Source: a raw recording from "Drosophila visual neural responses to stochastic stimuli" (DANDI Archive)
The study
The authors alter ion channel expression in single neuron types of the fly motion-detection circuit and ask how the timing of excitatory and inhibitory inputs relates to the speed tuning of the direction-selective cells T4 (light edges) and T5 (dark edges).

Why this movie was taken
It is one of many recordings, not selected for its content and possibly uneventful. By its label (T4T5_GC6f_Slo) it is a genetic control: a female carrying the slo (potassium channel) overexpression transgene with no target cell type. T4 and T5 in the optic lobe express GCaMP6f, brighter when calcium rises; two-photon imaging, 930 nm. Left: fluorescence, fixed contrast. Right: dF/F against each pixel's 25th percentile in this clip, -33.5% (black) to +243% (white), so brightness there is relative change. The clip covers 0 to 59.69 s, the first 780 of 12762 raw frames, four averaged per frame (about 0.31 s at the stated 13 Hz; the header's 3 Hz is taken as an error), lightly smoothed. Visual stimuli were used in the session, but their content and timing here are not stored. Stripes or uniform flicker are probably stray stimulus light; black margins and jumps may come from motion correction. Bleaching is uncorrected. No scale; orientation unknown; no structures are labelled.

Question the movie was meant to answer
Where and when does calcium change in T4 and T5 neurons of this control fly during a visual-stimulus session?

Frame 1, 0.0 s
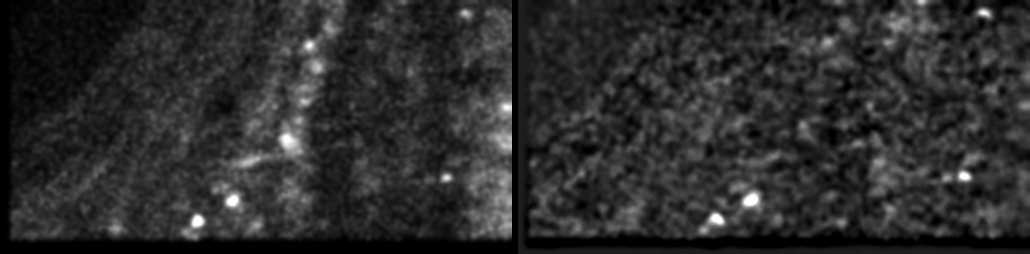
T4 and T5 are the fly's first direction-selective motion neurons. From other work, T4 dendrites in the medulla compare excitation and inhibition from neighbouring points in space for moving light edges, and T5 dendrites in the lobula do the same for dark edges; both send axons into four direction-tuned layers of the lobula plate. The relative timing of those inputs helps set the preferred speed. Slo is a calcium-activated potassium channel that can speed membrane repolarisation, but with no target cell type here, the circuit should work normally and serve as a baseline.

GCaMP6f outlines this neuropil as faint oblique bands, a beaded strip with a fine process joining it, and a brighter zone beyond a dim gap. These are probably sheets of T4/T5 dendrites or axon terminals, though I cannot assign them to layers.

Most of the tissue is near its baseline calcium, with only noise-like dF/F. A few compact spots stand far above their own baseline: two close together beyond the end of the fine process, and others near the brighter zone. They may be varicosities or neurites with raised calcium, but tissue displacement or later bleaching could also make them stand out. The beaded strip is bright yet barely elevated in dF/F, so its brightness probably reflects dense or strong labelling rather than a response.

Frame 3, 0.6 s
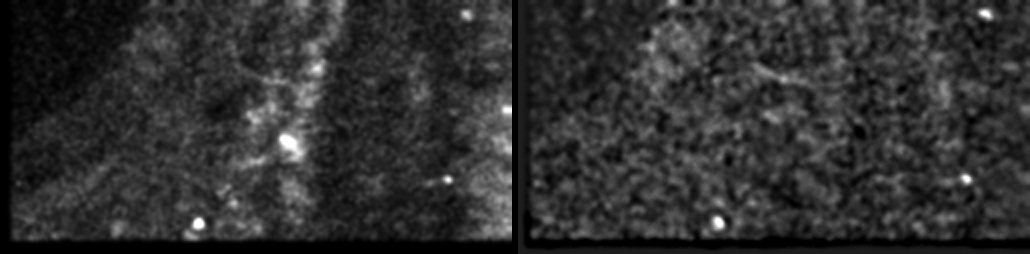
One T4/T5 varicosity, the more inward of the paired spots beyond the fine process, is probably clearing calcium. Allowing for tissue shift, its GCaMP6f signal falls smoothly from about 170% above its own baseline to 100% at 0.3 s and 40% at 0.6 s, while its close neighbour and the spots near the brighter zone stay high. Slow bleaching would not extinguish one spot and spare the next, and the fall is of the order expected for GCaMP6f. A loss of focus confined to this spot remains possible.

Other neurites rise over the same 0.6 s. A diffuse patch at the neuropil's outer edge and another within the dim gap climb from near baseline to about 50% and 40%, and a thin neurite running obliquely into the strip climbs to nearly 60%, holding its place once shift is removed. A third patch, in the upper part of the gap, peaks at 0.3 s and is already fading.

The outer neuropil as a whole also brightens by about a fifth, so a weak, broad response accompanies these local ones. Five other control flies likewise brighten in their first second, which suggests a common trigger, probably the onset of a stimulus or of the imaging light. It is not confined to one T4/T5 band.

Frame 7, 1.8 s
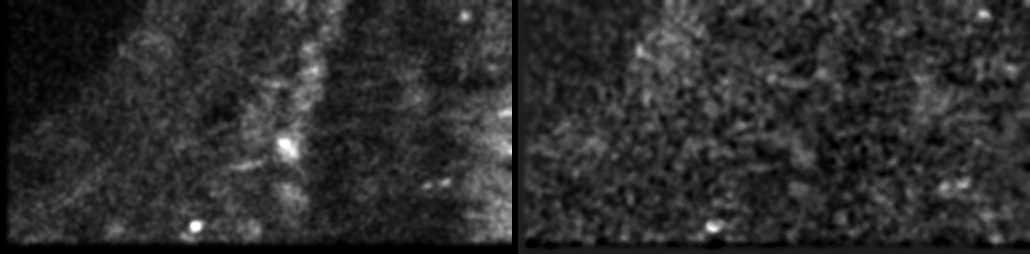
Several T4/T5 structures hold raised calcium together through 1.8 s rather than flickering separately. The diffuse patch at the neuropil's outer edge stays about 50% above baseline, and the patch within the dim gap stays near 40%, rising and holding in step although a dim gap and the strip lie between them. Neighbouring areas of the same size rise by only about half as much or less, so these are local responses on top of a weaker general elevation. Input reaching matching points of two T4/T5 arbor sheets could probably produce such a pair, but no connection between them can be traced.

The thin neurite entering the strip also stays raised: it changes position as the tissue shifts, but its signal is near 60% from 0.6 to 1.2 s and eases to about 40% by 1.8 s, a smooth course that fits calcium better than a process slipping in and out of focus.

Smaller events are less secure. A short process near the outer edge shows only at 0.9 s, and the spot beside the brighter zone dims and ends as two weaker points; both could be focus changes. The surviving paired spot flickers in dF/F while staying bright, so its fluctuations are not evidence of activity.

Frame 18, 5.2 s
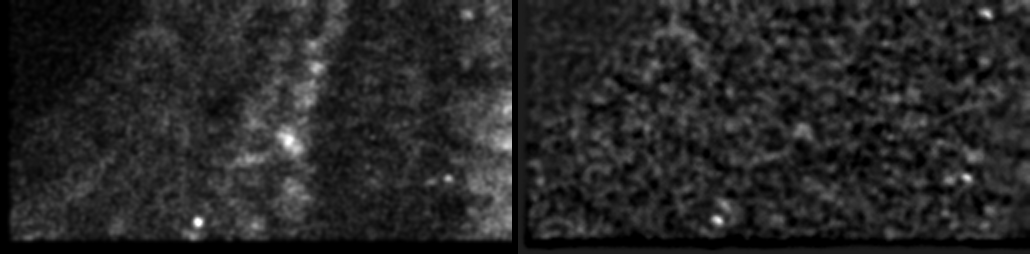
Calcium probably subsides in the T4/T5 structures raised since the first second. Allowing for shift, the outer-edge patch falls from about 50% above baseline at 1.8 s to 15% by 5.2 s, and the gap patch from about 40% to near zero over the same seconds. The thin neurite entering the strip loses its signal by about 4.5 s. The joint fall takes about three seconds, slower than GCaMP6f needs for a single brief transient, so input to these sites probably waned gradually. Bleaching alone would not return these sites to baseline while the strip stays bright.

The surviving paired spot behaves differently. It fades slowly and shows no transient, and between 3.7 and 4.6 s its dF/F shrinks to a rim before a bright core returns at 5.2 s. A steady spot sliding across its own baseline footprint leaves such a rim, so its apparent changes probably reflect tissue shift on top of slow bleaching or focus drift, not calcium.

At 3.1 s a short stretch beside the beaded strip rises along one narrow line and is largely gone by 3.7 s. A brief calcium rise is possible, but a shift would look similar.

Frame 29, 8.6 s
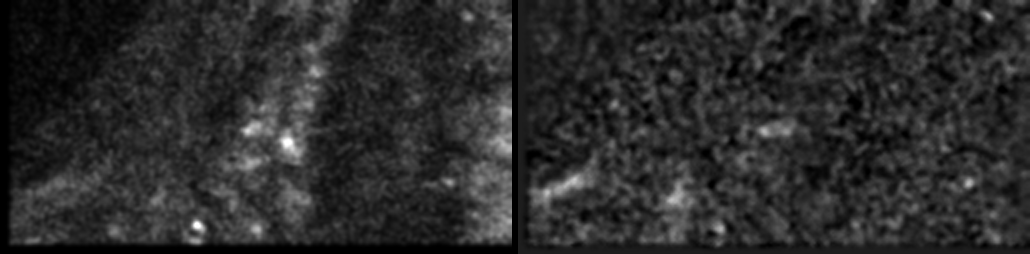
T4/T5 neurites stay near baseline calcium until 8.0 s, then several separate structures become active within about 0.6 s. At 8.6 s GCaMP6f brightens in an oblique neurite at the neuropil's outer end (about 65% above baseline), a diffuse patch near the surviving paired spot, and a short segment beside the beaded strip (each more than 50%). The outer neuropil as a whole also rises by roughly 9-15% from this moment, more than the brightening of the background outside the tissue.

Movement does not explain this well. The tissue lies almost exactly at its usual position at 8.6 s, the patches are broad and show no dark flank, and the outer neurite is absent at other quiet moments with the same position. The paired spot does turn from a compact point into a broken ring, so a small change in depth cannot be excluded.

In five other control flies of the same dataset, calcium signals also rise between 7.7 and 9.8 s of their recordings. A stimulus event on a common schedule probably drives the response here, although its content is not stored.

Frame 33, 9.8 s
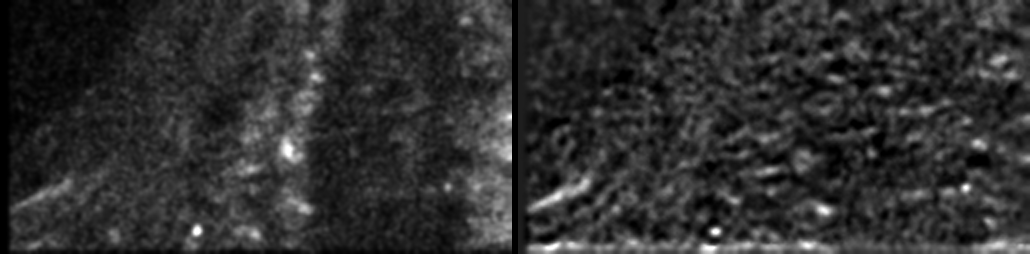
Some T4/T5 neurites now show the in-place decay expected of calcium being cleared, while another stays active. Allowing for tissue shift, the patch near the paired spot falls from about 57% above baseline at 8.6 s to 31% at 8.9 s and 16% at 9.2 s, and the segment beside the beaded strip falls from 50% to 25% and 16%. Both keep their places and decline over about 0.6 s, which suits GCaMP6f and strengthens the reading of the 8.6 s event as activity.

The outer neurite instead continues to rise, sharpening to a thin process and reaching about 100% at 9.2 s. It dips at 9.5 s and recovers to about 80% at 9.8 s, so calcium entry there probably continues beyond a single transient. Part of the dip may be the process slipping briefly out of focus.

Movement grows meanwhile: raised dF/F along the field's lower border and paired light and dark flanks mark a shift from 9.2 s. The short process joining the strip's brightest bead peaks at 9.2 s, during this shift, so whether its calcium rose is uncertain. The activity stays concentrated in a few neurites, over a weak general elevation.

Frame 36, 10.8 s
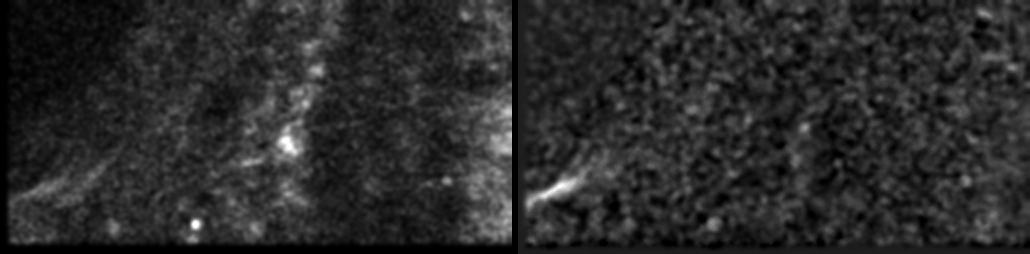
The outer T4/T5 neurite holds raised calcium through the largest displacement so far, which argues that its signal is not made by that displacement. The shift peaks at 10.2 s, when the lower border and scattered paired flanks are strongest and the neurite looks broken. Followed along its own path, however, it stays about 70-85% above baseline before, during and after. By 10.8 s the shift has gone and the paired spot is again a weak, even dF/F disc, yet the neurite remains raised.

Calcium elevated for more than two seconds is longer than GCaMP6f needs to report one brief transient, so this process is probably receiving sustained or repeated drive. It could be an axon or a dendritic trunk; the image does not say which.

Fainter strands run beside it, including a dimmer, curved process that lies farther from the neuropil's outer edge and is visible at its resting level. The two are distinct fibres of one bundle. A change of depth could still alter their relative sharpness. The beaded strip shows at most a faint rise.

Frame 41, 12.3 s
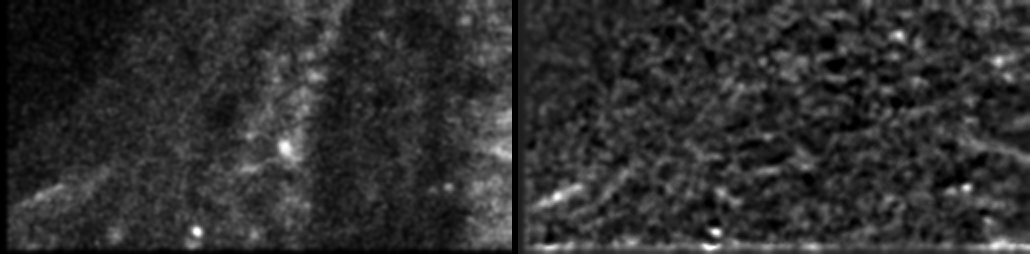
A second T4/T5 neurite joins the active one: a short, curved group between the outer neurite and the beaded strip rises briefly above baseline. It is detectable at 11.1 s, strongest at 11.4 s when GCaMP6f fluorescence also brightens there, and nearly gone by 11.7 s. GCaMP6f could follow a calcium transient this short. The rise begins while the tissue is settled and the paired spot is quiet in dF/F, so calcium is probable, although a process crossing the focal plane remains possible.

The outer neurite stays active throughout. Allowing for shift, it is about 65-70% above baseline around 11 s, peaks near 105% at 11.7 s and is still about 80% at 12.3 s, even though its outline narrows as the tissue moves. Sustained or repeated calcium entry explains this better than a tilting bundle.

From 11.7 s the paired spot splits into light and dark halves and the lower border brightens, so many small patches now reflect movement. One broader patch, in the upper part of the dim gap, still rises to about 20% at 12.0-12.3 s after shift is removed, and may be a weak response.

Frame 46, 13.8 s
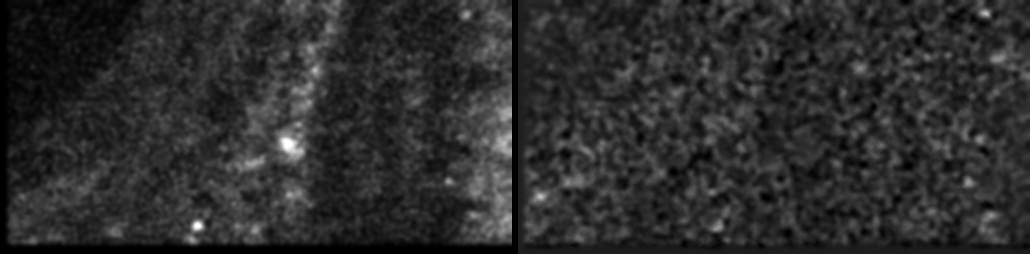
The outer T4/T5 neurite is winding down, but it has not returned to baseline by 13.8 s. Along its own path the GCaMP6f rise falls from about 80% at 12.3 s to about 50% at 12.6-12.9 s, partly recovers to roughly 65% at 13.2-13.5 s, and is near 40% at 13.8 s. A decline over more than a second with a partial rebound is too slow for GCaMP6f clearing one brief transient, so drive to this process probably continued and weakened.

Its changing outline has a different cause. The sharp dF/F streak breaks up while the tissue is displaced, and a longer, fainter curved strand appears beside it at 12.6 s. That strand lies on the path of the neighbouring process seen at rest, so a shift or tilt probably brought it into view rather than new activity.

The lower border stays raised through 13.2 s and weakens by 13.8 s, when the paired spot also loses its light and dark halves. The neurite therefore remains partly raised after the tissue settles. The spot beside the brighter zone dims in dF/F. The beaded strip stays bright without a clear rise.

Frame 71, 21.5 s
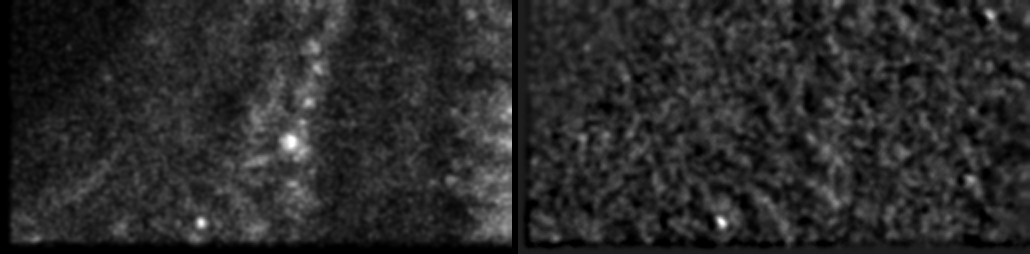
The outer T4/T5 neurite completes a slow return to baseline calcium. It is still 30-40% above baseline near 14 s, rises briefly to about 50% at 15.4 s, falls to about 20% by 16 s and is at baseline by 20 s. From onset to rest its activity therefore lasted more than seven seconds, far beyond GCaMP6f's own decay, which suggests sustained drive that faded.

Another bout of displacement is clear at 16.3 and 17.8 s, when the lower border brightens in dF/F and the fine process joining the beaded strip rises beside a dark flank. Both largely clear by 19.1 s. The fine process shows a weak rise again at 20.3 s that is gone by 21.5 s; a small calcium rise is possible, but it is faint.

At 21.5 s the paired spot gains a bright dF/F core, but it and the strip's brightest bead have moved the same way, so a shift explains this better than activity. A curved process is sharply outlined in GCaMP6f near the outer end without a dF/F rise. It lies beside the path of the earlier active neurite, not on it, so its visibility at rest does not argue against calcium in that neurite.

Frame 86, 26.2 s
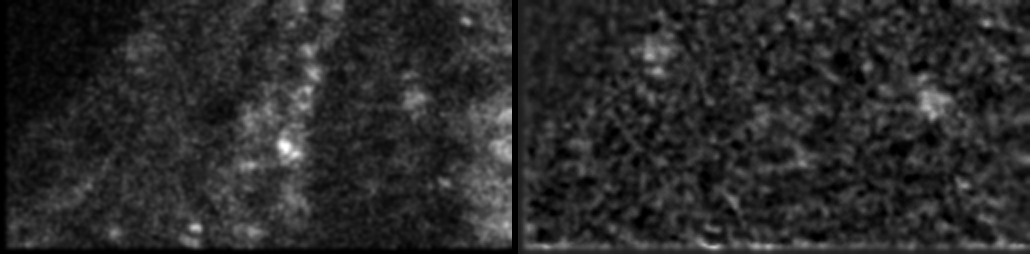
Two compact groups of T4/T5 neurites become active together at 25.5 s and are still raised at 26.2 s, giving clear candidates for local calcium activity. One lies in the outer neuropil, on the far side of the beaded strip from the dim gap; the other lies within that gap, near the brighter zone. Both are at baseline at 25.2 s, then rise within 0.3 s to about 30% and 50%. The gap group peaks near 70% at 25.8 s and has begun to fall to about 60% by 26.2 s, while the outer group holds near 35%.

Much the same two places rose and fell together in the first seconds of the recording. A second joint rise makes chance focus changes unlikely, and suggests that the same input, or the same few cells, engages both sites; no connection between them can be traced.

Movement is a weak competitor. The lower border is raised and the paired spot shows a rim in dF/F, but the rise survives correction for shift, other areas of the same size stay flat, and at 22.2 s a brighter border came with no such patches. The tissue was mostly quiet between 23.1 and 25.2 s. The beaded strip shows no broad rise.

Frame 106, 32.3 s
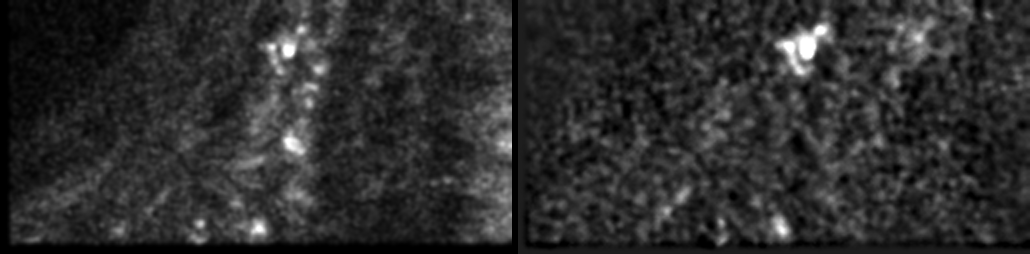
T4/T5 neurites now become strongly active in separate structures one after another. First, the two patches of 26.2 s finish clearing: the gap patch falls from about 60% to 40% to 10% by 26.8 s, in place and at a rate suited to GCaMP6f.

A long oblique neurite running toward the beaded strip rises faintly at 29.2 s, is nearly quiet at 30.2 s, then rises from 31.1 s to a peak above 90% at 31.4 s along its whole length, while the strip's brightest bead stays in place. The two ends of its path coincide with the patch and strip segment that rose at 8.6 s, so the same neurite, or its close neighbours, was probably active then.

By 32.3 s that neurite has faded to a short remnant. A lobed cluster beside the upper strip begins at 32.0 s and jumps to about 150% at 32.3 s, and a compact spot near the lower border rises with it to about 70%. A diffuse patch across the upper gap reaches about 50%, and the outer neuropil as a whole brightens by some 12-20%, the largest such step of the recording so far apart from its start.

The slight tissue shift cannot produce these rises in place. Five other control flies also become active between 31.4 and 34.5 s, so a shared stimulus event is a probable cause.

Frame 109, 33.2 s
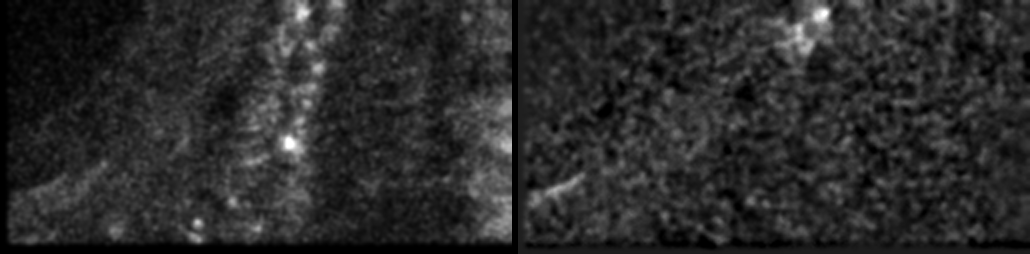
The lobed T4/T5 cluster beside the upper strip now shows the in-place rise and decay expected of a calcium transient. It broadens to its peak at 32.6 s, breaks into lobes as it dims at 32.9 s, and leaves a weak remnant at 33.2 s. The strip's brightest bead stays put without a comparable dF/F change, so displacement alone explains this poorly. A fall over about 0.6 s suits GCaMP6f as calcium is cleared.

Activity probably also reaches neighbouring structures in turn: a bead just beyond the cluster is strongest at 32.9 s, after the cluster's peak, and still elevated at 33.2 s. A curved neurite next to the earlier oblique one lights up at 32.6 s and is gone by 33.2 s, while the outer neurite peaks at 32.9 s. These thin processes could still be crossing focus. The patch across the gap fades by 32.9 s. A few cells, driven visually or spontaneously, could account for this; no whole layer responds.

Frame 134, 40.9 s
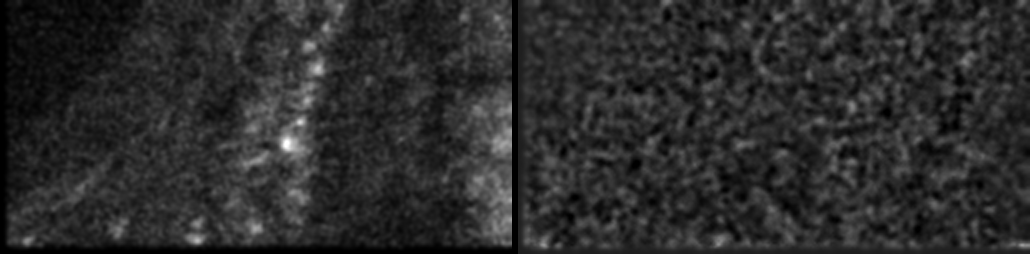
T4/T5 neurites return close to baseline calcium by 34.5 s and stay there through 40.9 s, so the activity of 31-33 s was a discrete episode rather than the start of sustained firing. The lobed cluster's remnant and the bead beyond it, still elevated at 33.2 s, have both lost most of their dF/F within 1.3 s, in line with GCaMP6f decay as calcium is cleared. That bead also fades from the fluorescence while the strip's brightest bead stays in place, which supports a calcium transient.

The outer neurite clears faster this time: about 75% above baseline at 32.9 s, it is near 30% at 33.8 s and below 10% at 34.5 s. Only a slight, diffuse elevation returns there around 36 s, without a sharp streak, and it is too weak to call. The process outlined at 40.9 s is mainly its curved, resting neighbour in the same bundle.

The raised lower border at 34.5 s indicates a slight shift, yet no cluster reappears with it. At 40.9 s a faint arc and weak spots barely exceed noise. The quiet probably reflects a phase of the session without effective input to these cells, though its content is unknown.

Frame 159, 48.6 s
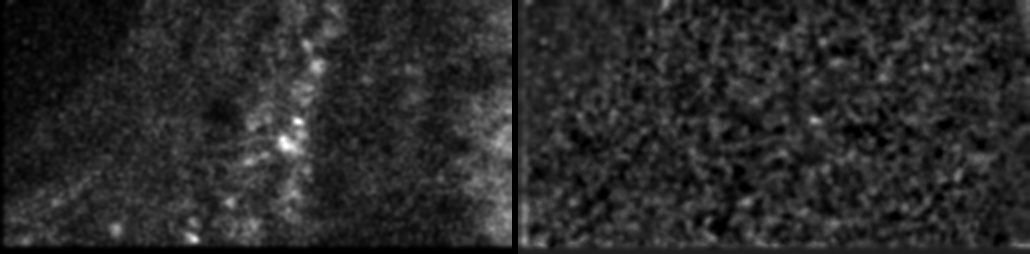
T4/T5 neurites stay at or near baseline calcium for these eight seconds, extending the quiet that followed the 31-33 s episode. The beaded strip and brighter zone remain visible in GCaMP6f without a sustained dF/F rise, and the curved resting process near the outer end is still outlined, so the tissue is still in view and its quiet is not simply loss of focus. The outer neurite beside that process shows no active streak. A faint patch beside the upper strip at 43.4 s is gone by 44.9 s and is too weak to call.

The lower border brightens at 46.2 and especially 47.4 s, marking another slight shift, yet no cluster appears with it. This modestly supports calcium, rather than lateral movement alone, as the source of the 32 s cluster.

The small bead next to the strip's brightest bead stands out at 48.6 s, but it has not suddenly become active. It has brightened gradually since about 31 s, while the paired spot and the spots near the brighter zone slowly faded. Such opposite slow trends suggest a gradual change of focal depth, with bleaching contributing to the fading spots, rather than calcium entry into one varicosity.

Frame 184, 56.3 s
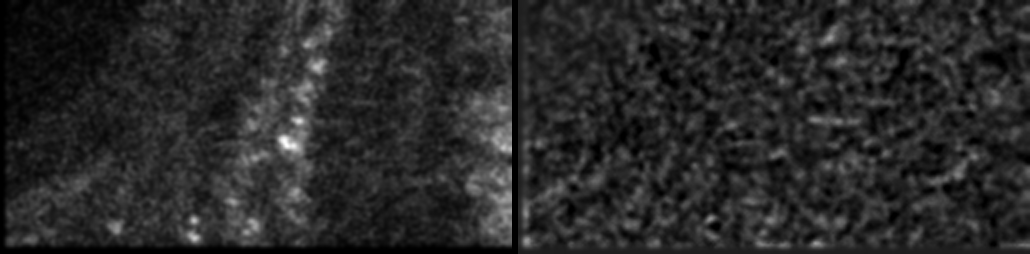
T4/T5 neurites stay close to baseline calcium through 56.3 s, with no episode like that of 31-33 s. The beaded strip and brighter zone remain in view without a sustained dF/F rise. A faint, diffuse elevation along the lower strip at 51.1 s is largely gone by 52.3 s and is too weak to call. A small patch within the dim gap, lower than the pair seen at 25-26 s, then rises to about 30% at 52.6 s and fades by about 53 s. It may be a weak local response, but it stands alone.

The small bead beside the strip's brightest bead does not flash repeatedly. Its fluorescence stays at the raised level it had reached by about 48 s, and it looks clearer or fainter in dF/F as the tissue shifts. At 55.1 s the fine process joining the strip brightens beside a dark flank and paired oblique flanks cross the outer neuropil, so displacement is the likely reason the bead stands out then.

By 56.3 s a thin straight line appears between the strip and the dim gap. It could be a neurite coming into focus or a brief scan-line disturbance, and it does not establish calcium spreading from the bead.

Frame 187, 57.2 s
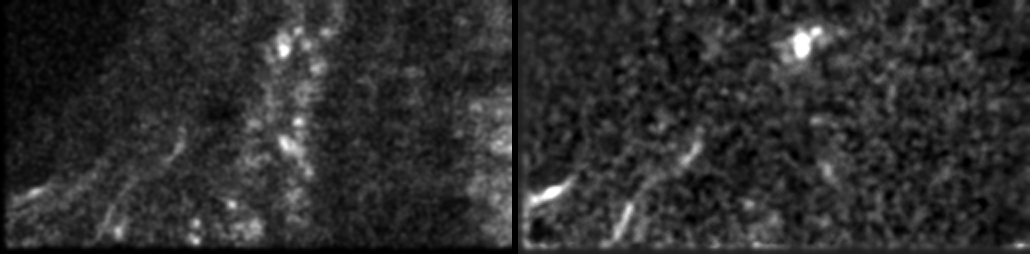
A second episode of calcium entry begins in the upper cluster. T4/T5 neurites are quiet at 56.3 and 56.6 s; then the cluster beside the upper strip rises to about 60% at 56.9 s and 120% at 57.2 s, as one large lobe with a smaller bead. GCaMP6f brightens in place at both steps, while the strip's brightest bead and the paired spot hardly move, so displacement explains this poorly. The cluster occupies much the same ground as the one at 32 s, suggesting that the same few dendrites or terminals are active again.

The outer neurite starts with it, weakly at 56.9 s and strongly (about 75%) at 57.2 s. A long curved neurite appears clearly at 57.2 s. Its path matches the one that lit at 32.6 s, just after that cluster, and not the oblique neurite that led at 31.4 s, which stays quiet. The order is thus the same in both episodes: cluster first, curved neurite about 0.3 s later.

The onset comes about 24.6 s after the earlier cluster's, and the outer neurite also began near 8.5 and 32.5 s. Five other control flies become active between 55.7 and 58.2 s, so a repeating stimulus cycle probably drives these cells.

The straight line at 56.3 s vanishes within one frame, so it was probably a scan-line disturbance.

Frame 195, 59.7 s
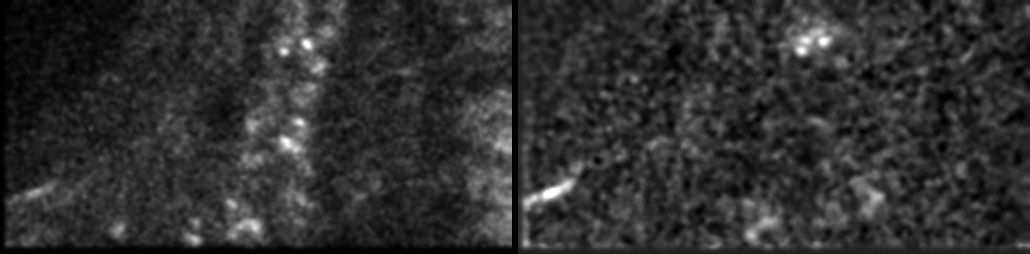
The T4/T5 cluster beside the upper strip completes a second rise and fall, which probably reflects calcium entering and being cleared from a few dendrites or terminals. It peaks at about 150% at 57.5 s, falls to about 65% by 58.2 s and is below 30% at 58.8 s. As at 32-33 s, activity then reaches the bead just beyond the cluster, which peaks at about 80% at 58.5 s when the cluster has lost more than half its signal. This repeated order suggests that neighbouring arbors are recruited in turn, perhaps as a stimulus crosses their receptive fields.

The other neurites decay more slowly. The outer neurite peaks near 140% at 57.8 s and is still about 80% at 59.7 s; the curved neurite falls by about half by 58.8 s; varicosities near the lower border stay raised. The curved neurite looks doubled at 58.2 s, as if displaced during averaging, but no large shift accompanies the slow decays, so sustained calcium in the outer neurite is the likelier reading.

The cluster's beads brighten again at 59.4 and 59.7 s, in fluorescence and dF/F, which is probably renewed calcium entry. The clip ends during this second rise, with activity concentrated in a few structures over a weak rise of roughly 10-15% across the outer neuropil.

